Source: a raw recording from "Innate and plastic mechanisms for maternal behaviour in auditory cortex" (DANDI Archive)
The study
Mouse pups away from the nest emit ultrasonic distress calls, and virgin females can learn to retrieve them while co-housed with a mother and litter. The authors imaged calcium in excitatory or inhibitory auditory cortex neurons of female mice during tones, recorded pup calls and tempo-morphed calls, to ask how much call sensitivity is innate and how pup experience and oxytocin shape it.

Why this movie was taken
It is one of many recordings comparing animals with different pup experience, not chosen for what it shows. It is an in vivo two-photon view of left auditory cortex in mouse EV30 (C57BL/6), an experienced, co-housed virgin. The calcium indicator (name not recorded) is in excitatory neurons; a cell brightens as calcium rises with firing. Pup calls with changed inter-syllable intervals were played; the session name suggests morphs of prototypical call 61f (our reading). Sound times are not stored, so brightening cannot be tied to a sound. One grey panel, 230 frames about 0.26 s apart, 0 to 58.62 s, cut from a longer recording (raw frames 196-429 of 1628). A 5-frame (1.3 s) running mean and smoothing blur brief events; fine flicker is photon noise. Contrast is fixed; motion and bleaching are uncorrected. No scale; orientation may be rotated or mirrored.

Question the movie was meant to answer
Do excitatory neurons in this field change brightness while tempo-morphed pup calls are played, and if so which cells, when and for how long?

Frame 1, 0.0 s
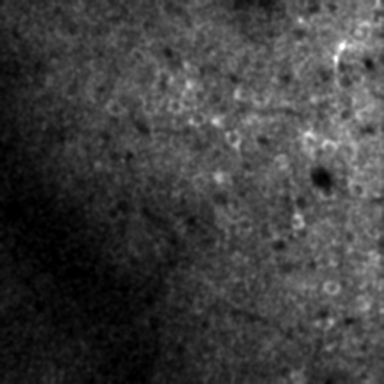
Excitatory neurons in the auditory cortex of this co-housed virgin carry a calcium indicator in their cytoplasm. Many appear as rings, because the indicator is largely kept out of the nucleus. The haze between the rings is neuropil, the mesh of dendrites and axons through which the cells receive input. Blood vessels contain no indicator: the large dark oval is probably a penetrating vessel in cross-section, and the thin dark streaks are smaller vessels. The small dark spots could be capillaries or unlabelled cell bodies.

When thalamic and cortical input drives a neuron to spike, voltage-gated channels admit calcium, the indicator brightens within a fraction of a second, and the signal fades over roughly a second as calcium is pumped out. Local inhibition usually keeps such firing sparse. The experiment asks whether these cells tolerate altered intervals between pup-call syllables, a timing sensitivity that pup experience may reshape.

At this moment most somata are barely brighter than the neuropil, suggesting little strong synchronous firing. A few rings near the large vessel and a beaded, curved neurite stand out, but one frame cannot separate raised calcium from heavy expression. Neurons in the dark region are poorly sampled, probably through weak expression or vessel shadowing, so its darkness does not mean silence.

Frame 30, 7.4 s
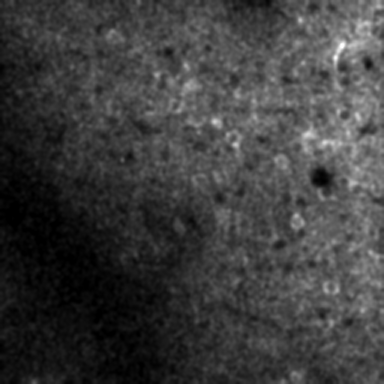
Excitatory firing stays sparse here: a few cells change calcium at separate times while most hold steady. One soma well to the left of the large vessel is bright at the start and back near neuropil level by about 1.8 s, as calcium cleared after earlier spiking would look. The cluster above it changes far less; its rings mostly lose and regain sharpness, so focus is the likelier cause there.

Two thin structures carry the next events. Beside the dark patch at the upper edge, a spot and the fine process attached to it brighten from about 1.3 s, are strongest near 2.0 s and fade after 2.6 s. Below and to the left of the vessel, a tiny spot flares at about 2.3 s, peaks near 3.1 s and is nearly gone by 3.8 s. Both are smaller than a soma, so they are probably dendrite or axon segments, or the edge of a cell. At 5.9–7.4 s a soma far from these, in the dim upper tissue, rises to almost twice its resting brightness, peaking at 6.7 s, and is still faintly visible at 7.4 s.

Such staggered events suggest individual inputs or spontaneous firing rather than a shared volley, but without sound times neither can be tied to a call. The curved neurite and most rings by the vessel stay nearly constant, so their brightness probably reflects strong expression or high resting calcium rather than a burst.

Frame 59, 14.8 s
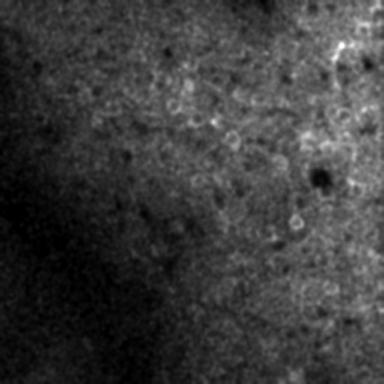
The clearest event is a single excitatory neuron between the curved neurite and the large vessel. Its cytoplasm is dim until about 11.3 s, forms a bright ring by 12.3 s, steps up again at 13.6 s, holds to 14.3 s and has lost most of its signal at 14.8 s. The two steps probably reflect two short groups of spikes, each followed by calcium clearance, although smoothing blurs the onsets. The ring surrounds a dark spot already visible at 7.4 s, so at least one such spot is the nucleus of a quiet, labelled neuron, not a capillary or unlabelled cell.

Other cells come first. A small soma left of the vessel, with a short process toward the neighbouring ring cell, brightens weakly around 9.5–10.3 s. The tiny spot below and to the left of the vessel flares again at 11.0 s, and a soma at the dim far edge more than doubles its brightness at 12.3 s. Their staggered timing still favours sparse recruitment over a field-wide volley. A shared sound could contribute, but without sound times that remains a guess. The neuropil rises only a few percent around 11.5 s, far too little to explain these local increases.

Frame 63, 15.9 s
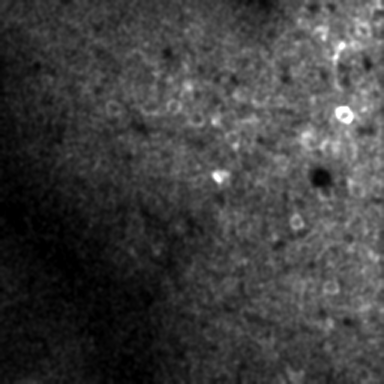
Two excitatory neurons now fire strongly, starting within about half a second of each other, while most of their neighbours stay quiet. The first is the same neuron, between the curved neurite and the large vessel, that was active at 12.3–14.3 s. Its signal had fallen almost to rest, so this is a fresh and much stronger bout of spiking rather than the tail of the earlier one. It is faint at 15.1 s, clearer at 15.4 s, bright at 15.6 s and thicker still at 15.9 s. Its dark nucleus persists as the cytoplasm fills with calcium, as expected from spikes opening voltage-gated channels.

By 15.9 s a second soma, many cell widths to the left of the vessel, lights up from near background. It is the soma that was already bright in the first second of the recording, and it is solid rather than ringed, so the focal plane may graze its edge. A soma beside the upper neurite also brightens, more weakly, and a faint ring emerges in the dim tissue beyond the left cluster.

Such close timing across separated cells could reflect a shared sound or local network drive; chance is possible. The neurite stays steady, and a focal shift is unlikely to explain two such large, local rises.

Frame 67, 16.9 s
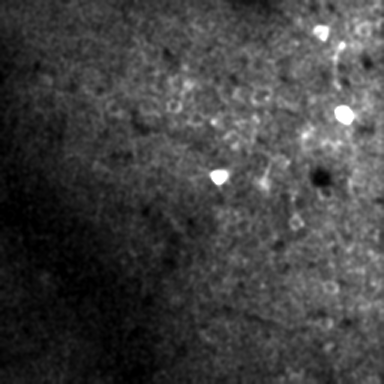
A small group of excitatory neurons is now active together, while most labelled cells stay near baseline. The neuron below the curved neurite and the one far left of the vessel keep gaining calcium and stay bright through 16.9 s, so their spiking probably outlasts a single brief event. The first cell's dark nucleus is lost by 16.4 s. Display saturation and out-of-focus cytoplasm could hide it, so calcium need not have entered the nucleus.

The soma beside the upper neurite climbs to its peak and joins them. Between the left cell and the vessel, the small neuron first seen near 10 s emerges from 16.1 s with its thin process, probably a dendrite carrying calcium from back-propagating spikes or synaptic input. A weaker ring appears between the left cluster and the neurite.

The neuropil also brightens by roughly 5% across the field, peaking near 16.6 s, while the unlabelled vessel does not. Elsewhere, neuropil calcium follows local population activity (PMC9950142), so many axons and dendrites may be active too, although a change of imaging depth could do the same. The three largest somatic rises begin within about half a second, which favours shared drive, perhaps a sound or local recurrent excitation, over coincidence. The 1.3 s averaging stretches the rises, so firing order is uncertain.

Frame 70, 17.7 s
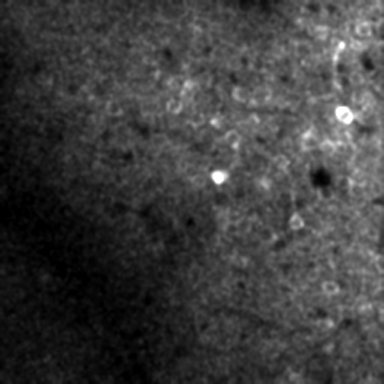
The co-active group is now winding down, with each neuron losing signal at its own pace. The soma beside the upper neurite falls fastest, keeping only about a third of its rise by 17.7 s, so it probably fired a shorter burst than the others. The neuron left of the vessel dims alongside it but is still above rest, while its thin process is almost lost. The neuropil has returned nearly to its earlier level. The 1.3 s averaging could stretch one brief event into much of this rise and fall, and a passing focal shift may contribute to the loss of the process.

The two strongest cells stay bright, probably because they fired more spikes or are still firing. Even so, the far-left soma's bright area shrinks, and the neuron below the neurite shows its dark nucleus again from 17.4 s. That return supports display saturation as the reason it vanished, with the indicator still mostly excluded from the nucleus. No new strong responder appears, so recruitment remains sparse, whether sound-driven or spontaneous.

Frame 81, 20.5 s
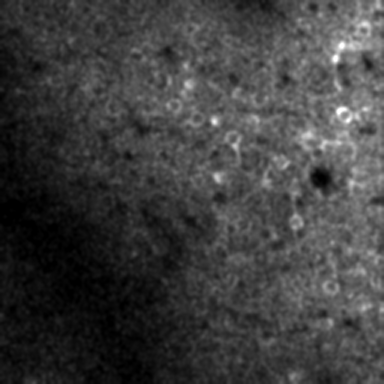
The co-active group fires again: three of its neurons dip around 18 s, then gain calcium together. By 18.9 s the far-left soma has regained its full bright area, the nucleus of the neuron below the neurite is almost hidden again, and the soma beside the upper neurite makes a smaller second rise that peaks near 19.2 s. A second bout of spiking, roughly 2 s after the first, probably renewed calcium entry before the first load had cleared. A repeated shared input, perhaps successive sounds, would explain the joint timing better than chance. A slow wobble in focus is harder to invoke, because quiet ring cells across the field show no matching dip and recovery, though it cannot be excluded.

After 19.5 s all three decline. The upper soma is back at rest and the far-left soma is close to background by 20.5 s, while the third cell still holds a bright ring around its reopened nucleus.

Several somata and fine processes, including a dendrite below one ring cell, and a second bead on the neurite sharpen together near the end. This suggests a small focal shift, which may exaggerate the far-left soma's loss, rather than new firing.

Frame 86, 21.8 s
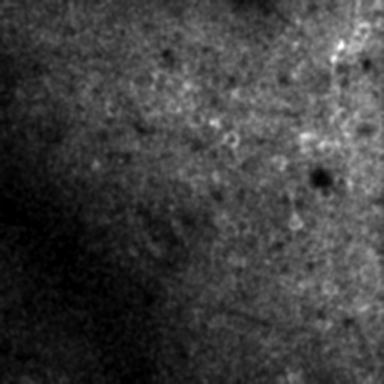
The strongly active excitatory neuron below the curved neurite seems to have finished its episode, but clearance alone probably does not explain its fading. Its ring is still bright at 20.7 s, weak by 21.2 s and almost lost in neuropil by 21.8 s. Because the 1.3 s averaging would stretch even an abrupt loss over about this long, the true drop may be sharper than calcium extrusion and indicator unbinding would give.

Other cells point to tissue movement. The whole field steps slightly sideways between about 21.0 and 21.8 s, and the lower neurite and the dendrite below one ring cell fade together as several quiet rings lose definition. The neuron below the large vessel turns from a ring into a filled, tapering soma without clearly brightening. The plane probably now cuts its cytoplasm above or below the nucleus, so this is not calcium filling the nucleus.

The far-left soma of the earlier episode dims to a pale remnant. A separate small spot, much farther out in the dim tissue, emerges faintly from 21.0 s. It could be a fine process or the cap of another cell, weakly active or brought into focus. No strong new responder appears.

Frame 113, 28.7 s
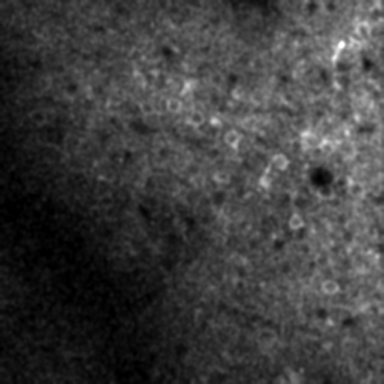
Excitatory firing falls to a low level for about six seconds, then one neuron near the large vessel becomes active. The strongest cells of the earlier episode do not re-light, and the small spot far out in the dim tissue is gone by 23.0 s. Only weak signals return: the soma at the dim far edge near 22.5 s and the one in the dim upper tissue near 25.6 s. Both were active before, but the tissue is also shifting sideways here, so focus may reveal them.

The small soma left of the vessel, active near 10 and 17 s, is faint by 27.6 s and stands out from 28.2 to 28.7 s, with its short process running toward the neighbouring ring cell. This probably reflects spiking that fills the soma and a proximal dendrite with calcium. At the same time a soma just beyond the left cluster brightens weakly, so the two may share input.

Most other changes look like focal drift: the neurite appears as a continuous curve around 23–24 s, then shortens. The neuron below the vessel regains its dark nucleus without a large change in brightness, supporting the earlier plane-shift reading. Several left-cluster rings sharpen from 26.4 s, more likely through focus than joint firing.

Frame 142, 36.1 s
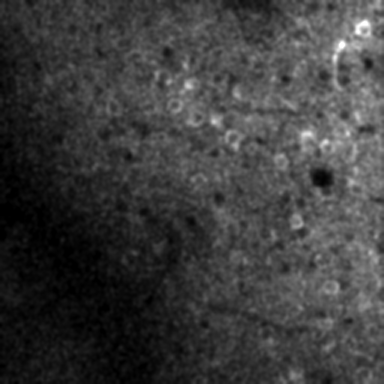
Excitatory firing stays sparse here, passing from the small neuron left of the large vessel to a different one in the upper corner. The first cell's soma and process are almost lost by 29.9 s, so its burst was probably short, though a focal shift could have removed the thin process. A weaker spot returns at the same place near 31.0 s without the process and is gone by about 32.3 s, perhaps a few more spikes or the soma passing back through focus. The soma beyond the left cluster also makes a second weak rise at 31.5–32.5 s, so these two cells again overlap, but too faintly to establish shared input.

The upper-corner neuron, just beyond the neurite's bright end, has a faint ring at 34.8 s, a strong one from about 35.1 s and keeps it to 36.1 s. That plateau is about as long as the averaging window, so the burst itself may have been well under a second. Its dark nucleus stays clear, so the calcium rise is seen mainly in cytoplasm. Nearby rings do not brighten comparably, which argues against focus alone.

Above the vessel, one neuron's ring becomes crisper by 36.1 s, and the neurite looks longer and more continuous. Both changes could be focal drift.

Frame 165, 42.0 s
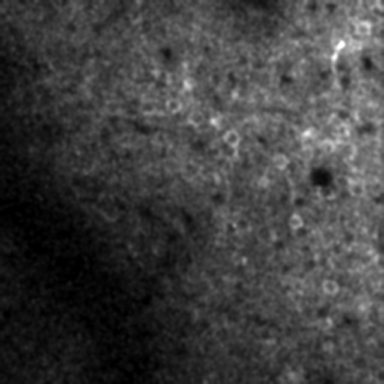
One whole excitatory neuron next to the curved neurite lights up, branches and all, soon after the upper-corner neuron's burst has ended. From about 37.4 s the neurite brightens and a fine branch appears running up from its bright end. By 38.1 s a compact body beside that end flares, with another long process leaving it on the far side. The body is as large as the other active somata, peaks at 38.4–39.2 s and is nearly gone by 39.9 s. Its several tapering branches suggest a soma and its dendrites, loaded with calcium by spikes that spread back into the arbor. Focus alone explains this poorly, because the rings beside it keep their shape and place, though the plane does begin to drift after 39 s and may hasten the loss.

The upper-corner neuron brightens a second time at 37.9–38.9 s, less than before, and a beaded process near the upper edge does so slightly earlier. Stray light from the bright neighbour may add a little, but the far side of the ring rises too, so these neighbouring cells may share input.

From about 39.9 s the small neuron left of the large vessel re-lights with its process, peaks at 41.0 s and is faint by 42.0 s. It has now appeared several times, suggesting intermittent short bursts. Most other neurons stay near baseline.

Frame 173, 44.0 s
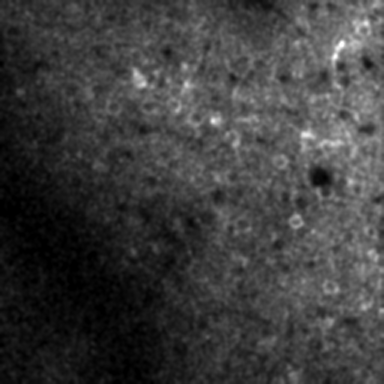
An excitatory neuron just beyond the left cluster probably fires its strongest burst so far, although the plane of focus shifts at the same time. The soma was weakly bright near 28.7 and 32 s; now it emerges from neuropil by about 43.3 s, is bright and tapered by 43.8 s, at about twice its resting level, and holds at 44.0 s. It looks filled rather than ringed, as expected if the plane cuts cytoplasm beside the nucleus. The soma at the dim far edge nearly doubles over the same second, peaking near 43.5 s, and a compact soma at the cluster's near end strengthens by about a tenth. The three may share input, but chance or focus could explain the overlap.

The focal shift shows in other cells: the previously crisp ring beside that compact soma loses its outline from about 43.0 s, while fine processes and faint rings appear elsewhere. These are unlikely to be new firing. The small neuron left of the vessel fades from view by 42.7 s, so its latest appearance was again short. The curved neurite stays bright, but the neighbouring body and second process do not light up again.

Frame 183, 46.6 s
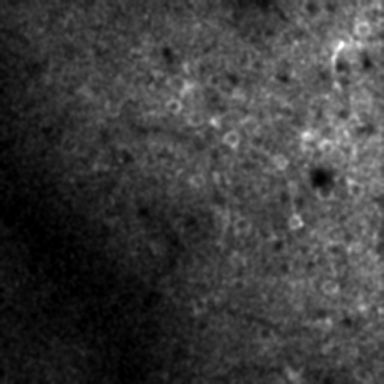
The neuron just beyond the left cluster quickly loses its signal, so its burst was short. Its soma is bright at 44.0 s, faint by 44.5–44.8 s and back at rest by about 45 s. The fall is as gradual as the rise, about a second each, rather than the abrupt flat-topped step a one-frame jerk of the tissue would leave after averaging. Brief spiking followed by calcium clearance therefore fits, although a slower drift of its cytoplasm through the plane could do the same. The dim far-edge soma fades over the same interval, which keeps a brief shared input possible. The compact soma at the cluster's near end fades more gradually.

No strong new responder follows. Several quiet neurons instead regain crisp rings with dark nuclei, including the one beside the compact soma and one in the upper corner. A thin process, probably a dendrite, links the positions of two ring cells below and left of the large vessel at 45.8–46.1 s, then partly fades. Because these changes occur together without large brightening, the plane has more likely drifted through the cells than the cells fired jointly. The curved neurite stays bright.

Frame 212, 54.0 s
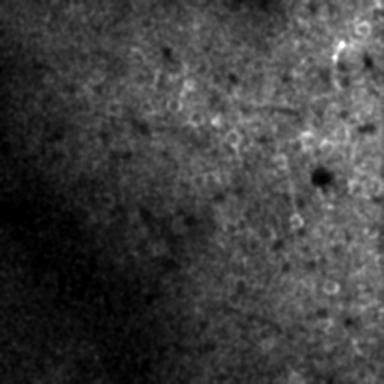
One excitatory neuron in the dim lower tissue fires briefly, while the rest of the field stays near baseline with no co-active group like the one around 17 s. From about 50.4 s its soma emerges as a ring around a dark nucleus with a process on one side, nearly doubles in brightness by 51.2–51.5 s, and is gone by 52.7 s. The rise is fast, the shape is that of a labelled cell and the better-expressed rings do not change in step, so a short burst of spikes fits better than a focal shift. Calls may or may not have been played here, because a sound can leave most cells unrecruited.

Most other changes fit a drifting focal plane. A thin, dark vessel above and left of the large one is hard to see at 46.6 s, emerges by 47.9 s and is sharp at 54.0 s. It contains no indicator, so calcium is unlikely to explain its appearance. The dendrite joining the two ring cells below and left of the large vessel is clear again by 54.0 s, while neither soma brightens much. A short process beside the upper of these cells shows at 49.1 s and is lost by 50.2 s, also without a somatic rise. The curved neurite and the compact soma stay bright, probably from strong expression or high resting calcium.

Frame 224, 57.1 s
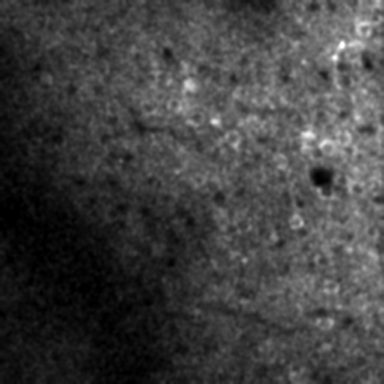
Small neurites carry the sharpest signals here. Below the large vessel, several compact spots and a short process near the lower edge brighten together from about 54.3 s, peak near 55.0 s and have mostly faded by 56.1 s. The neuropil around them rises by roughly 6–10%, against about 2% in the upper tissue. The ring cells among them keep their outlines, so a local volley of calcium in axons and dendrites, from synaptic input or spikes in cells outside the plane, explains this better than a simple focal shift. A brief tissue movement is still possible.

After 56 s neuropil brightens more widely. A soma in the dim upper tissue, active near 6.7 s, re-brightens at about 56 s and one in the left cluster fills out, so modest firing is possible in both. Some changes are drift: the large vessel gains a small lobe below it, the thin vessel to its upper left loses its sharpness, and the dendrite between the two ring cells fades. A dim process also shows beside the neurite's bright end, where the intense body flared at 38.9 s. Focus evidently reveals this labelled structure at rest, but it is far fainter now, so the earlier flare probably needed a calcium rise as well.

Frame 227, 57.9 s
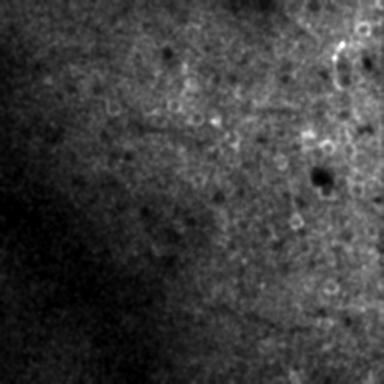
No strong new burst appears among the excitatory neurons, and the left-cluster soma that filled out after 56 s is already losing its signal. It is bright at 57.1 s, clearly weaker by 57.3 s and only a pale patch at 57.9 s. The neuropil dims at the same time, by roughly 5% over the whole field, while the unlabelled large vessel stays equally dark. Falling calcium across many axons and dendrites would fit, but so would the plane moving to a dimmer depth. The 1.3 s averaging hides how abrupt the soma's loss was.

Focal drift is also at work. A faint partial ring emerges in the dim tissue beyond the left cluster, and the upper-corner neuron's ring sharpens around its dark nucleus. The neuron to the right of the bright ring above the large vessel loses its rounded outline. The unlabelled vessels also change in clarity, which calcium cannot explain. The process from the neurite's bright end fades while its lower curve becomes more continuous, supporting the suspicion that focus controls how many of these branches are visible at rest.

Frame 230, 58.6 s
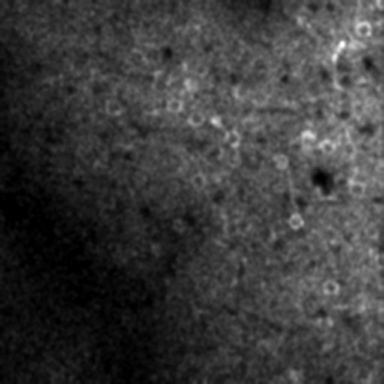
Excitatory firing stays near baseline as the recording ends: no soma bursts, the neuropil keeps dimming, and the plane again drifts through quiet cells. The dendrite between the two ring cells below and left of the large vessel, faint at 57.9 s, is a continuous line by 58.4–58.6 s without a matching rise in either soma. It probably belongs to one of them and only passes the other, so its visibility does not show a connection.

Several neurons around the left cluster and below the large vessel regain crisp rings together, and the partial ring beyond the cluster looks more closed. A thin unlabelled vessel streak below the cluster fades meanwhile, which calcium cannot explain. The bright ring above the large vessel weakens along with the neuropil, through calcium clearance or focus.

Over this minute, the episode from about 15 to 21 s remains the best candidate for shared drive; most other activity was brief and confined to one or a few cells. Without sound times, none of it can be called a pup-call response.

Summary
Excitatory auditory cortex neurons of this co-housed virgin fired sparsely over the minute. Spiking opens calcium channels, so the cytoplasmic indicator brightens and then fades as calcium is cleared; most labelled cells stayed near the neuropil level. Single neurons were active at separate times early on, most clearly one below the curved neurite at 12.3–14.3 s. From about 15.4 s that same neuron fired far more strongly, overlapping with three others: one far left of the large vessel, one beside the upper neurite and a small one left of the vessel. Neuropil rose by about 5% with them. The first three dipped near 18 s and recovered together by about 19 s, and all had faded by about 21.8 s. Shared input is probable. Later activity involved one or a few cells at a time: the small neuron left of the vessel (28.7, 31.0 and 41.0 s), an upper-corner neuron (35.1–36.1 s), a branching neuron beside the neurite (38–39 s), a neuron beyond the left cluster (43.8 s), one in the dim lower tissue (51.5 s) and a group of neurites below the vessel (55 s). Many other changes fit focal drift, because unlabelled vessels also sharpened and blurred. Quiet rings with dark nuclei dominate the end.

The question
The movie answers it partly. Some excitatory neurons clearly changed during the session. The cells below the neurite and far left of the vessel rose from 15.4–15.9 s and stayed bright for about five seconds; the soma beside the upper neurite was bright for only about one to two seconds (16.9 s frame), with a smaller second rise near 19 s. The small neuron left of the vessel was active at least five times, for one to two seconds each, and the other later cells for about one to two seconds. Most cells looked much the same at 0.0, 46.6 and 58.6 s. Without sound times, the movie cannot show that calls caused any event or that tempo mattered. Averaging blurs onsets, and drift leaves weaker changes uncertain.

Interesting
The small neuron left of the large vessel is the most repeatedly active soma, near 10.0, 16.9, 28.7, 31.0 and 41.0 s. The gaps of roughly 2 to 12 s show no fixed rhythm. It is also active several times in two other recordings of this field from the same mouse, one with morphed and one with prototypical and non-prototypical calls. That could mean a broad response to calls or high spontaneous firing. Confidence that it is active is high; its cause is open. Recovered sound times and silent periods would decide.

Three strongly active neurons rose within about half a second of each other, dipped and recovered together at 15.4–19.2 s. They may share input or a persistent network state. Confidence is moderate to high that they were jointly active, and moderate that the dip was neural, since quiet cells showed no matching dip. Motion-corrected traces, repeated trials and silent periods would help separate these.

The flare beside the neurite at 38–39 s has a soma-sized body and several branches, so it is probably one neuron's calcium rise spreading through its dendrites. Confidence is moderate, because parts of the same structure show dimly near 55–57 s when the plane drifts. Fast multi-plane imaging with a calcium-insensitive structural label would distinguish calcium from movement.

